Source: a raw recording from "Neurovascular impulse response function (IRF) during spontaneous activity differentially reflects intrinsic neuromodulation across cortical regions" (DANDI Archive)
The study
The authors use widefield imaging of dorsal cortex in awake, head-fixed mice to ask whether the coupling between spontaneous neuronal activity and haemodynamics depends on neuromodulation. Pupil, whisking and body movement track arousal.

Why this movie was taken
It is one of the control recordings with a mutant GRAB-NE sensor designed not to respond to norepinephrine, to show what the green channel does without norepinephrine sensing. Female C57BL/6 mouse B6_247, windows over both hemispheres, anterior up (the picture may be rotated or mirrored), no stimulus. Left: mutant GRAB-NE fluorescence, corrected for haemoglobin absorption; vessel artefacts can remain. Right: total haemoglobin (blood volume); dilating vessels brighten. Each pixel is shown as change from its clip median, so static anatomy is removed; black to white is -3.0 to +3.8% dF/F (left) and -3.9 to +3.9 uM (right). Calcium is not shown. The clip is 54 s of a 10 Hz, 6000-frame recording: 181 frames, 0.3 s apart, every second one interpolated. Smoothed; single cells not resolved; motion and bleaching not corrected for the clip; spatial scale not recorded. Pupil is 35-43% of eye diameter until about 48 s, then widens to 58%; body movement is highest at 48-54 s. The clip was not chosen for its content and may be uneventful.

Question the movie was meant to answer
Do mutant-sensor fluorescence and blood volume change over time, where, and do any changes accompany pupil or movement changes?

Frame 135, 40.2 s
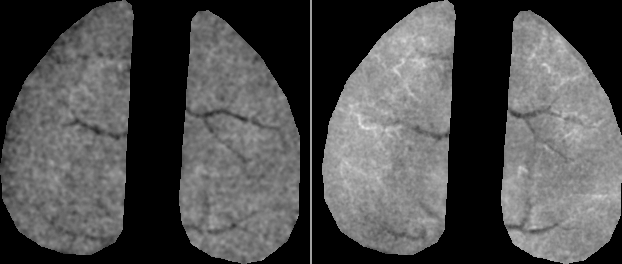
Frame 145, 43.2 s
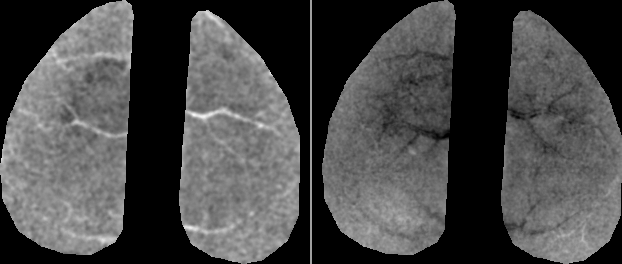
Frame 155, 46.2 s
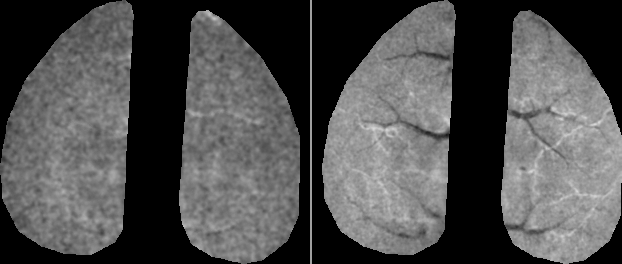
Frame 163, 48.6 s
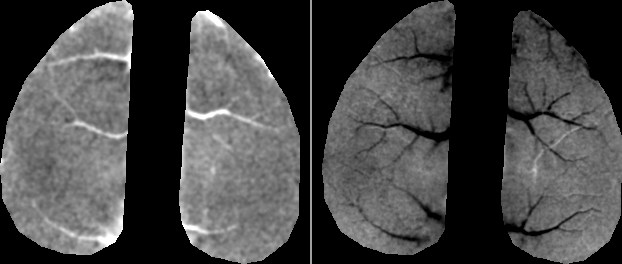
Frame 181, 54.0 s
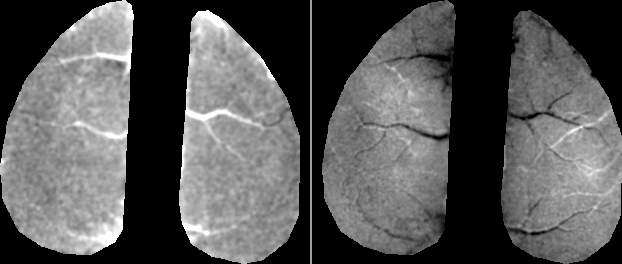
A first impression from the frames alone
Veins fall to the display floor while neighbouring arteries are full, and the fall begins before movement peaks. Seen: at 46.2 s laterally entering branches are filled while midline trees are low. By 48.6-52.2 s the veins and their tributaries are black, even where a filled branch crosses a depleted oblique tributary. They ease by 54.0 s. Opposite signs at one crossing argue against simple illumination change or uniform volume loss. Inference: either true venous emptying that makes room for arterial dilation, or oxygenated blood in veins misread as low total haemoglobin. The early start, as the pupil climbs, could be preparatory.

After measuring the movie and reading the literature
Brain surface veins dim as mice move
In one awake mouse the large veins draining toward the brain's midline lost blood signal during a bout of movement while nearby arteries gained it; the same change occurs at many but not all bouts in other clips and has already been published.

What decides between vein emptying and misread oxygenation, separate HbO/HbR or vein diameter, is absent from these clips. The one timing test that could be run went against a preparatory signal.

The observation itself is there. In the main clip, 5 of 5 midline-draining trunks in both hemispheres fall: vein minus parenchyma goes from +0.60 uM at 10-24 s to -1.83 uM at 48-54 s, while arteries go from -0.24 uM (30-40 s) to +0.93 uM. Up to 37% of vein pixels reach the display floor, 7% by 54 s. A bright artery and a dark venous branch cross in the same frames.

Image movement contributes but does not explain it all. The trough is 1-2 px off centre and lacks the bright flanks of defocus. Loss is -1.60 at 46-48 s with almost no vertical shift, whereas a true shift frame gives the opposite pattern. Interpolation, smoothing and median subtraction cannot give neighbouring vessels opposite signs, though the authors' two-wavelength conversion could give part of the venous loss.

It repeats, imperfectly. Clear examples occur in 3 of 5 other movies, two in other mice. Over all bouts veins fall in 15 of 21, against 30 of 62 quiet positions; six bouts go the other way. Correlation with movement is strong in the same mouse's second clip (r -0.70) but weak at zero lag in 723, 724 and 907. The nearly motionless mouse lacks it, with a poor mask.

The fall does begin before the movement peak, as a ramp from about 25 s that leaves baseline persistently at 43.2 s. But veins are lower just before a bout in only 6 of 20 bouts, 5 of 19 outside this clip, and the earliest trunk lies in cortex that is itself low in haemoglobin.

I favour real venous volume loss (about 70%). Pressure or arterial swelling as its cause is inference. Oxygenation misread as low total haemoglobin stays open (about 18%): roughly 1 uM of false loss per 10 uM oxygenation shift at unfavourable pathlengths, by my estimate; the GRAB channel argues against it only weakly.

The finding is in print. PMC11931294 reports, over 2343 locomotion events, an early HbT fall in large midline draining veins while arteries fill, and proposes that it makes room for arterial blood. The source paper was not found, so whether it shows this is unknown. What is left is small: both hemispheres in one field, and one sustained low phase in one clip.

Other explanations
1. Oxygenated venous blood misread as low HbT (about 18%). Test needed: HbO and HbR maps; not available. For: HbT comes from 525 and 625 nm with fixed pathlengths, per a same-design system. With extinction values from memory, a 10 uM oxygenation shift gives 0.7-1.1 uM false loss when the 625 nm sensitivity is 0.5-0.2 of that assumed, so 20-40 uM would be needed. Against: that model makes corrected GRAB at veins darker, but it brightened by about 2% dF/F. Weak test: GRAB at veins also brightens in shift frame 125 (+1.77), where HbT is bipolar.
2. Lateral image shift (about 6% as main cause; certainly a contributor). For: trough 1-2 px off centre, large late shift term. Against: loss precedes the vertical shift; one-signed profile.
3. Defocus (about 6%). Predicts bright flanks and the same sign in arteries; neither seen. Mechanical pressing of veins against the window is not separable from the main explanation.
4. Preparatory emptying before movement: the test came out against it. The bin before a bout is lower than the preceding 4 s in 6 of 20 bouts (main 1/1; the others 5 of 19).
5. Uniform illumination or bleaching: excluded by opposite signs in neighbouring vessels.

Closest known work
PMC11931294 (opened; figures not viewed): 2343 locomotion events in 40 awake mice. HbT in large midline draining veins falls early at locomotion onset while arteries rise; the authors suggest a space-saving mechanism and discuss intracranial pressure, which another group found to rise just before locomotion. Same: midline-draining pial veins, HbT, opposite artery sign, early timing, same proposed reason; diameter across veins likewise not resolved. Differs: treadmill, one window, brief dip followed by a rise, whisker-region veins rising. Left as new here: both hemispheres and tributaries in one field, and one longer low phase (6 s or more) with a slow ramp before it, seen in one clip.
PMC11177117 (opened in part): imaging method only.
PMC4181491 (search opening only): dural vessels constrict during locomotion; not pial veins.
PMC9010417 (search opening only): locomotion and sensory-evoked haemodynamics; not opened.

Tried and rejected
- A pre-movement lead: 6 of 20 bouts, fewer than half.
- Main-clip correlations with movement (-0.63) and pupil (-0.66) come from one ramp and say nothing about timing.
- Movement correlation in 723, 724 and 907 does not stand out at zero lag.
- GRAB-derived vein masks fail in the Thy1 sensor mice; 907 needed a hand-restricted mask, and 880's flat trace is a weak negative.
- GRAB as witness for volume against oxygenation: contaminated by image shift.
- A step onset at 46.2 s: replaced by a ramp.
- Display processing: alternate frames are interpolated, and timing and counts in checks (onsets) and 37 use real frames only. Median subtraction fixes the zero level, so 'empty' is relative to the clip, but cannot make neighbouring vessels move in opposite directions. Smoothing (0.8-1.5 px) blurs vein width and prevents a diameter measurement. The authors' two-wavelength conversion could produce part of the signal (rival 1). The 54 s excerpt ends in the aroused state, so full recovery is not seen and the late veins look darker against a mostly quiet median.

